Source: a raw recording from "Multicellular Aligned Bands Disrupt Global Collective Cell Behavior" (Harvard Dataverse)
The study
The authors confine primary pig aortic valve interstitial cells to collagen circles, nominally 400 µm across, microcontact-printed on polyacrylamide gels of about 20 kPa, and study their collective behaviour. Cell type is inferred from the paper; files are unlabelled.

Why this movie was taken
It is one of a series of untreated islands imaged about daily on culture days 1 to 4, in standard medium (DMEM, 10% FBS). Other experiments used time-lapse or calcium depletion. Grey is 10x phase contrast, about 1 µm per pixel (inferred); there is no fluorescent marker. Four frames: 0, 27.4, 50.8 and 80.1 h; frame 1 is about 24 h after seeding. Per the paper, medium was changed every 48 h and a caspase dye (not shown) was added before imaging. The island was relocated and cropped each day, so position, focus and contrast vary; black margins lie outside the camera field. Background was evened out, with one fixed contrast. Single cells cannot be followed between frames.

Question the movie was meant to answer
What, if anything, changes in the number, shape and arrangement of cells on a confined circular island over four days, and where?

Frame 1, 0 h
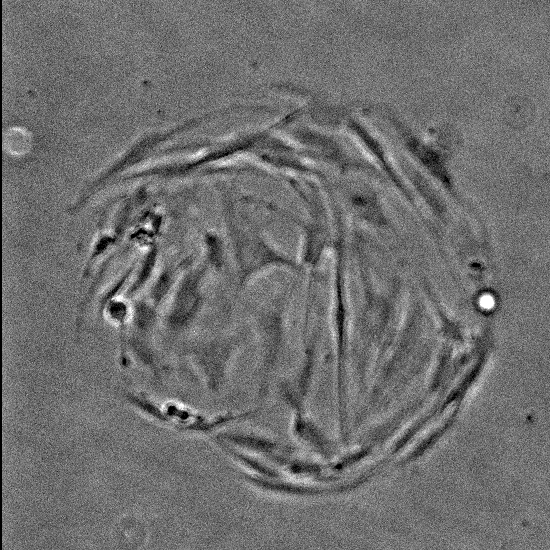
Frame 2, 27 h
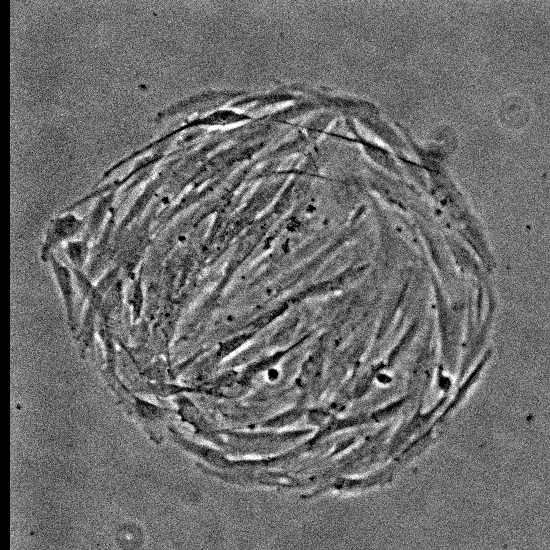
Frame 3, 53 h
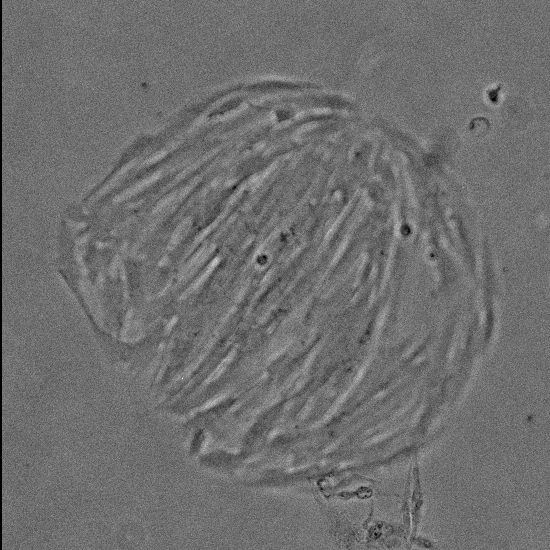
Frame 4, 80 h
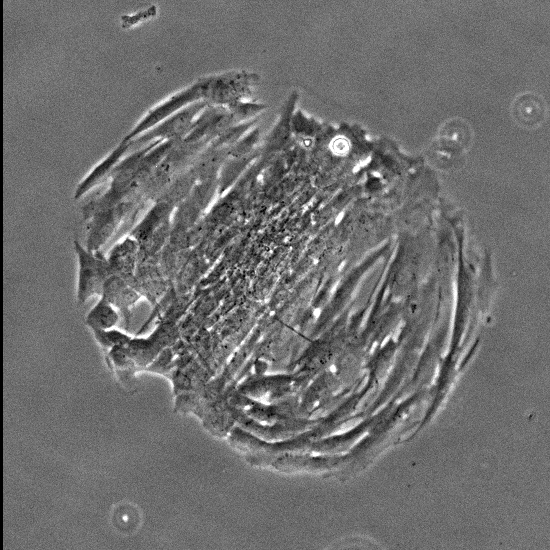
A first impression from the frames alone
A dense granular band along the axis joins the two failing borders. Seen: at 80 h a sharply textured strip of narrow streaks, grains and small bright points runs along the axis, and its two ends meet the damaged stretches of border. The flanks in the same frame keep separate smooth spindles, so focus alone does not explain it. Inference: the band could be a layered, contracted cord of cells, aligned matrix, shed vesicles, early mineral or dying cells. The colinearity with the border losses suggests that the cord and the retraction are one event, with material drawn inward along a line. A single snapshot cannot give the order.

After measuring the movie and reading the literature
Crowded, finely textured centre on valve-cell islands
By the fourth day on small round patches, pig valve cells form a crowded, finely textured centre in all four islands examined, stretched along the direction of cell alignment in three, while the rim is clearly lost near the ends of that direction in only two.

The strong version of the finding, one contracted cord that joins two failing borders, is not supported. What survives is that valve cells crowd into a finely textured centre by day 4, in four of four islands, and that the crowding is modestly stretched along the cells' common direction in three of four.

In this island the day-4 frame shows grains and short aligned streaks through the middle with smooth spindles on either side. Fine texture in the centre over the flank is 1.44, up from 0.87-1.20 on earlier days. Background division, fixed contrast and cropping cannot make such a within-frame difference; focus on a thicker centre could modify it. The flanks are grainy as well, and rotating the measuring strip changes little. To separate a band from a central patch I compared texture at equal radius, along the axis and at the sides: 1.18 here, 1.12 in 20-1, 1.22 in 8-1, but 0.92 in 7-1. None is significant alone, each of the three ranking third of 18 rotations.

Rim loss is a separate matter. Bare gel opening onto the outside fills 0.27 of the rim zone near the axis here and 0.12 in 20-1, with none at the sides. Island 7-1 has one small notch at a pole, and 8-1 is essentially intact, although its texture is the most axial. That sister meets, in part, the first reader's own refutation condition. Rotation tests of rim loss do not reach significance in any day-4 island.

The order also speaks against band first, though weakly. On day 3 the rim near the axis was already bare in the same two islands (0.13 and 0.155; seen directly), while central texture was still modest (centre over annulus 1.24 and 1.07). Blur can hide texture on day 3, so neither order is established.

Seen: texture, streak direction, rim gaps. Inferred: crowding of living cells, helped by visible nuclei in and beside the zone in 20-1. Untested: layering, contraction, matrix, death and mineral, because no height, nuclear or caspase images are available.

The source's title names multicellular aligned bands in this dataset. I could not open the paper, so its treatment of rim loss is unknown. The nearest paper opened describes central condensation and retraction of confined fibroblasts on soft substrates; another shows sheets that peel from edges and contract most along their alignment. What might be new is only that rim loss falls at the alignment axis, in two of four islands. Blind scoring of the whole daily series and hourly imaging from 27 to 80 h would test it.

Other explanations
1) Focus or processing artefact as the whole explanation, about 10%. Background division and fixed contrast act on whole frames or large scales, so they cannot make a within-frame centre-flank difference in fine texture; a crop cannot either. Focus on a thicker centre could modify it. Day 4 blurred by 2-3 px at day-3 contrast falls to 1.16-1.03 (observed day 3: 1.21), so absence on day 3 in this movie is not established.
2) General central crowding without a true band, about 35%. For: 7-1, and weak rotation contrast in all islands. Against: 3 of 4 elongated.
3) Dying cells, vesicles or debris as main source, about 20%. For: dark grains are enriched. Against: flanks are grainy, streaks are aligned. Not testable without the caspase images.
4) Early mineral, about 5%. The laboratory's review reports calcium after about one week in printed islands, later than this.
5) Rim loss as an independent failure at the poles, where cells meet the border end-on, about 45%. For: 8-1 has a band with no loss; loss is visible on day 3. Against: loss and elongation coincide in 2 of 4.
6) Handling detachment, about 10%. Against: on day 4 no bare rim beyond 60 deg of the axis in the two affected islands (0.000 in each). Partly for: 20-1 on day 3 has bare patches away from the axis (0.036).
Rivals 2 and 5 concern different parts of the claim and may both hold.

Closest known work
PMC8478414 (Xie et al. 2021; passages opened): nearest paper opened. Same: confined fibroblast-like cells on circular patterns retract and aggregate centrally on soft substrates. Differs: rat embryonic fibroblasts; central aggregation rather than an axial band. Left over: the axial direction of crowding (3 of 4) and of rim loss (2 of 4).
PMC13274700 (passages opened): dense NIH-3T3 sheets peel from edges and contract most along the alignment. Differs: PDMS, usually cut, whole-sheet detachment.
PMC10019763 (passages opened): myoblasts layer at stationary +1/2 alignment defects. Differs: crisscross layers, not a parallel band.
PMC10778193 (passages opened): same laboratory, summarises printed valve-cell aggregates with caspase and calcium. Differs: spheroids, later times.
PMC8767198 (abstract only): calculates defect positions of spindle cells in discs. Differs: no crowding or edge loss.
PMC10334361 (source; not opened): same data, band in title.

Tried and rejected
Border masks in a check failed on low-contrast and retracted islands; the radii in a check derived from them are discarded. A check crashed; discarded. A check outlines follow halos and closed the notch in 7-1, so bare gel connected to the outside was measured instead, and it finds that notch (peak 0.21 at 190 deg). A check also draws thin false bare slivers along several rims, so values near 0.02 are noise. Absolute fine power over days was rejected because contrast and focus vary. The texture ellipse was rejected as an axis: it disagrees with the cell axis (20-1: 115 v 14 deg; 7-1: 37 v 82 deg). Measurements against my reading: weak strip-rotation contrast, 7-1 elongation 0.92, 8-1 intact rim, non-significant rim rotation tests (p 0.13, 0.17, 0.57, 0.18 on day 4).

